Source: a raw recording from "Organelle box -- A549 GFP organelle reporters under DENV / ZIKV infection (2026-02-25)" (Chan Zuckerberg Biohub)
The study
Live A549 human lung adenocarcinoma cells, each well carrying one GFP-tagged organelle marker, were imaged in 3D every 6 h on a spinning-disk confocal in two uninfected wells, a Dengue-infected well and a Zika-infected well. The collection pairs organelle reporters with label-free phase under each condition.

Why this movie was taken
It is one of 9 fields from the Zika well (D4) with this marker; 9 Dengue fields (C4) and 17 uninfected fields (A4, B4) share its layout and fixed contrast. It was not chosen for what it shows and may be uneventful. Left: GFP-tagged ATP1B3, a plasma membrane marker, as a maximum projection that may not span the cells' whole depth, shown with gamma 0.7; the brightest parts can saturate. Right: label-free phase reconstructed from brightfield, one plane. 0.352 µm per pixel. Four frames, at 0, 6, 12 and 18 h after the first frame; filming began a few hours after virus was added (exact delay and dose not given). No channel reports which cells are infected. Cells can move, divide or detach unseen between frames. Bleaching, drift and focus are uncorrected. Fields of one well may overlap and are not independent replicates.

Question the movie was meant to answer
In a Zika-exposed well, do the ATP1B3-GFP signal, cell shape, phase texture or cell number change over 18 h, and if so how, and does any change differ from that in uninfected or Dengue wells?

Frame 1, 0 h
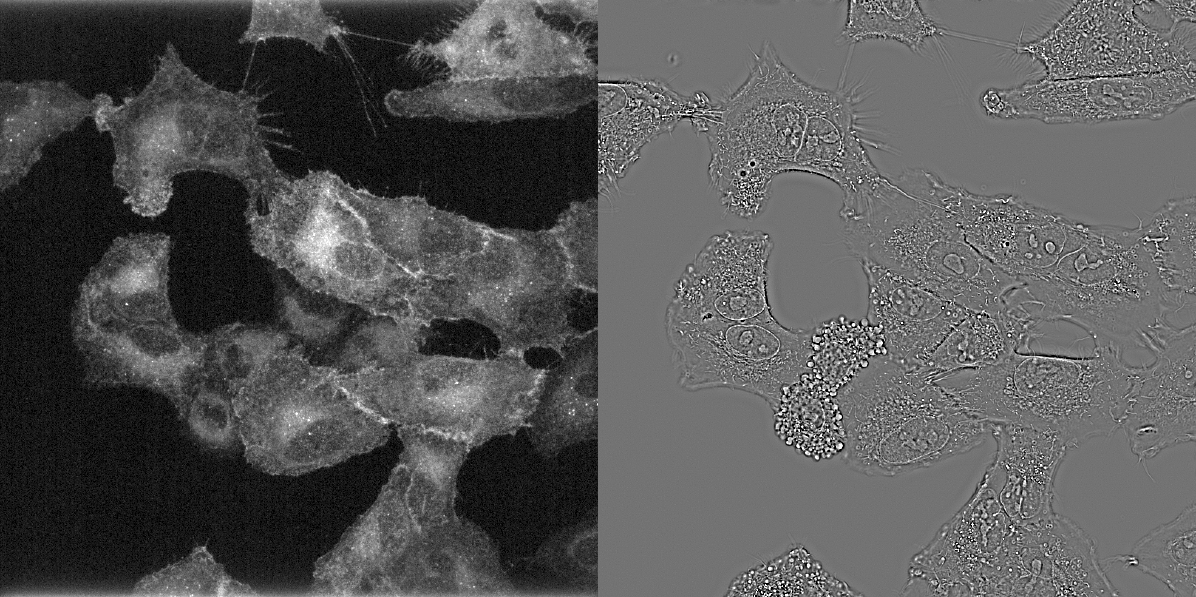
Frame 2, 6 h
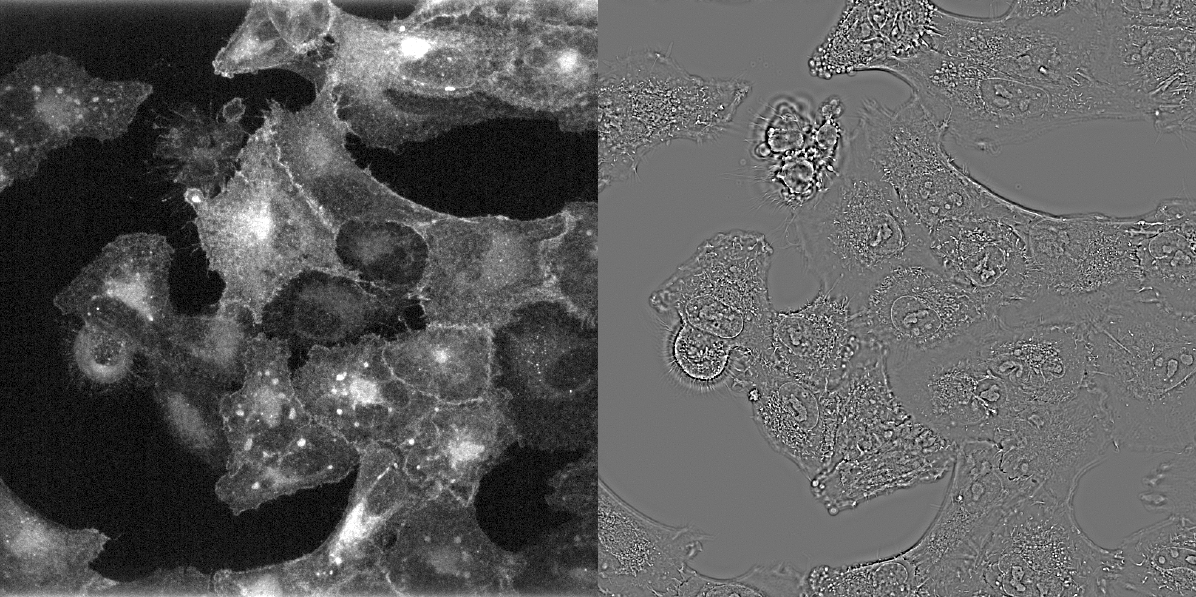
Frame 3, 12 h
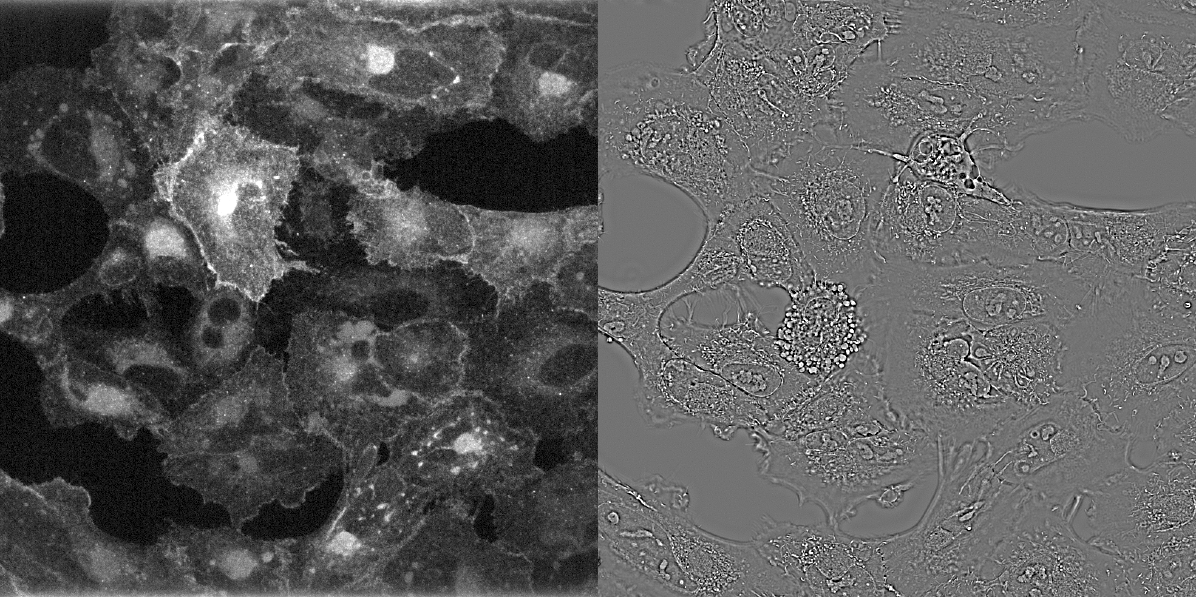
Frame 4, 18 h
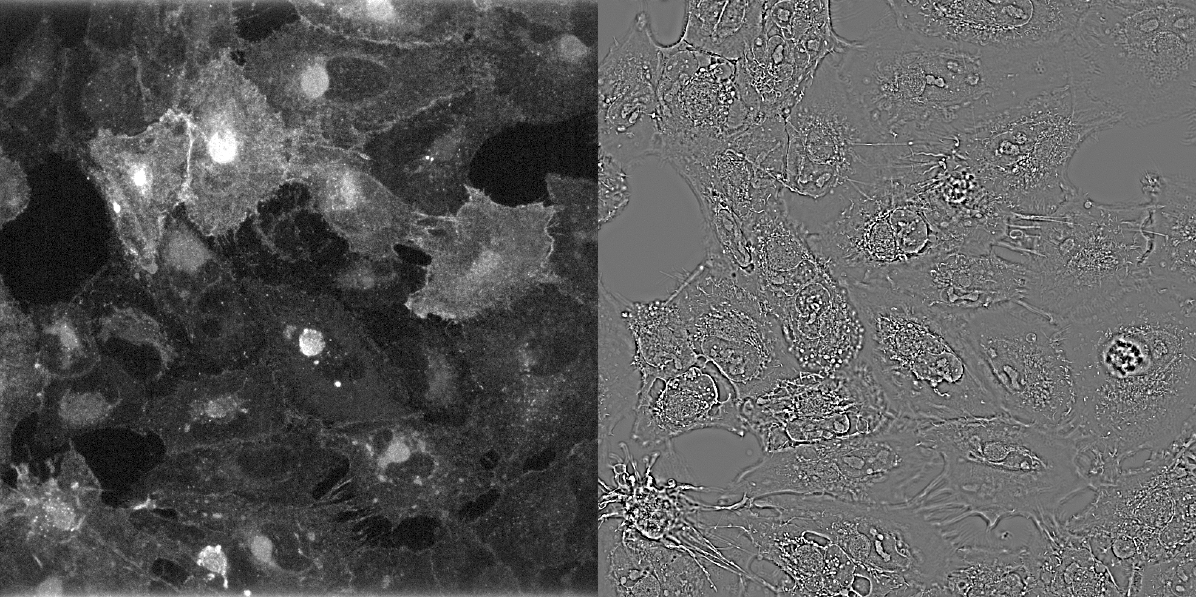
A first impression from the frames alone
Irregular internal ATP1B3 becomes a smooth, nucleus-indenting sphere. At 6 h the upper cell holds an irregular intense ATP1B3 mass against its nucleus. At 12 h the mass is smooth and about 10 µm across, and at 18 h it is dimmer but similar in size beside an indented nucleus. Rounding suggests merging or remodelling rather than simple filling of a Golgi ribbon. Coalescing ER clusters are reported in Zika-infected HeLa cells (PMC10754076), so a replication-compartment-like ER mass that holds newly made pump is one candidate. Overloaded reporter, stacked ER driven by GFP, or clustered Golgi and recycling endosomes are others. Automated counts rose in both Zika fields without a sustained rise in the uninfected fields, but there is one Zika well and infection is not marked.

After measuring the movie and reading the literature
Pump protein gathers in masses beside nucleus
In one Zika-exposed well, a tagged cell-surface pump subunit collects in compact, often rounded masses beside the nucleus (26 of 77 scored candidates, against 10 of 68 with Dengue and 1 of 47 uninfected), which may be the known viral factory made from endoplasmic reticulum, though no stain shows this.

What cannot be tested comes first. No channel marks infection, virus, ER or Golgi, so the identity of the masses is open. Frames 6 h apart cannot show merging.

What is seen: ATP1B3, a sodium-pump subunit that normally outlines the cell surface, sits in compact masses beside the nucleus. In the one target cell the mass is a smooth body of 90 µm² at 12 h and 97 µm² at 18 h, 2.7-3.2 times brighter than nearby cytoplasm. At 6 h half its pixels are saturated, so the claimed change from irregular to smooth is not secure. A nuclear dent is not established either.

In shuffled crops from 12 and 18 h, sharply bounded masses were scored in 26 of 77 Zika, 10 of 68 Dengue and 1 of 47 uninfected candidates, from two fields each. Within single frames, Zika exceeds uninfected (13/40 v 1/25, then 13/37 v 0/22), but Dengue is not statistically separated from uninfected. An automated ratio above 2.6 agrees for Zika: 27/79 v 2/76 Dengue and 1/58 uninfected. Several results weaken this. Absolute excess separates poorly (61/79, 43/76, 32/58); falling cytoplasmic signal in Zika fields inflates ratios. At 6 h one uninfected field matches the Zika fields by one threshold. Edge width did not discriminate. Blinding was imperfect, and there is only one Zika well.

Maximum projection can make a thick perinuclear region look bright, flatten a ring into a disc and mimic a nuclear dent. It was applied to every field, so it does not readily explain the Zika-uninfected difference, but it limits every statement about shape.

The favoured explanation, inferred at about 60%, is the ER-derived flavivirus factory. Published ER clusters grow, merge and converge into bodies of 50-300 µm², and 21 of 26 Zika masses have areas in that range. Infected A549 cells carry one-sided replication clusters, and unassembled pump subunits remain in ER. Against it, published Zika bodies in SNB19 cells are mostly toroidal, and 0 of 26 here show a dim centre, though that test had no known toroid as a control. Some scored objects are small or in dying cells. A compacted Golgi or recycling pool remains the main rival, since uninfected cells hold diffuse ATP1B3 at the same site.

The nearest opened papers, PMC8699624 and PMC10754076, already describe such bodies, their growth and nuclear bending. What is left as new is that ATP1B3-GFP shows masses of this kind in this well; trapping, mechanism and effect on the cell surface are untested. The deciding experiment is calnexin, GM130 and NS3 or dsRNA in the same ATP1B3-GFP cells, over several wells.

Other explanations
1. Compacted Golgi or recycling-endosome pool (about 20%). For: diffuse ATP1B3 lies at the same juxtanuclear place in uninfected cells; masses are filled, without a core (0 of 26). Against: sharp, smooth outline. Needs GM130 and Rab11; not runnable.
2. Aggresome or stress-driven ER mass (about 10%; overlaps with the main one). For: WNV/Zika induce aggresome-like clusters in A549. Needs vimentin and ubiquitin; not runnable.
3. Reporter-driven stacked ER or overload (about 5%). For: some tagged or overexpressed membrane proteins produce OSER (abstracts only). Against: same reporter scored 1/47 in uninfected wells. Needs photobleaching or EM.
4. Well difference, dying cells, thickness, contrast ratio or saturation (about 5% for the whole pattern). For: one Zika well; some dying cells; falling cytoplasmic GFP. Against: same display and projection in all fields; most masses are in flat attached cells. Needs more wells.

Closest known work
Nearest: PMC8699624 (opened, passages): fixed SNB19 cells, Zika ER viroplasm, toroidal or spherical, bean-like nucleus; DENV-2 similar. Same place, single body; differs in cell type, ER/viral stains, mostly toroidal.
PMC10754076 (opened, passages): live ER clusters grow, merge, converge into 50-300 µm² MRCs, about 16-28 hpi; DENV also forms MRCs. Differs: ER marker and viral proteins shown, HeLa for the expression work; no ATP1B3 in the passages read.
PMC13288479 (opened, passages): one-sided aggresome-like Zika/WNV clusters in A549; fixed, no ATP1B3 in passages read.
PMC13517270 (opened, passages): NS3 alone forms a spherical perinuclear structure that recruits ER.
PMC7363852 (opened, passages): pump inhibitors block Zika; no ATP1B3 localisation in passages returned.
PMC8192048 (opened, passages): unassembled pump subunits retained in ER.
PMC7708840, PMC9640912, PMC11915877 not opened (openings).
Left as new: only that ATP1B3-GFP shows such masses.

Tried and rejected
First mass detector picked up free cell edges; replaced. Its strict class still flagged 2 false-looking cell ends in uninfected2_1 at 0 h. First small-blob density did not separate conditions. A stricter count gave Zika 10, 39, 61, 45 and 4, 26, 36, 27; Dengue 14, 11, 15, 39 and 13, 14, 30, 47; uninfected 11, 5, 10, 19 and 5, 6, 9, 6, but marks cell borders and rims, and Dengue reaches Zika's level at 18 h, so it is not used as evidence for clusters. Edge width did not separate conditions. Absolute contrast separated weakly; centre-dip test found no toroids. Nuclear segmentation failed at 6 h. Last search refused by limit.

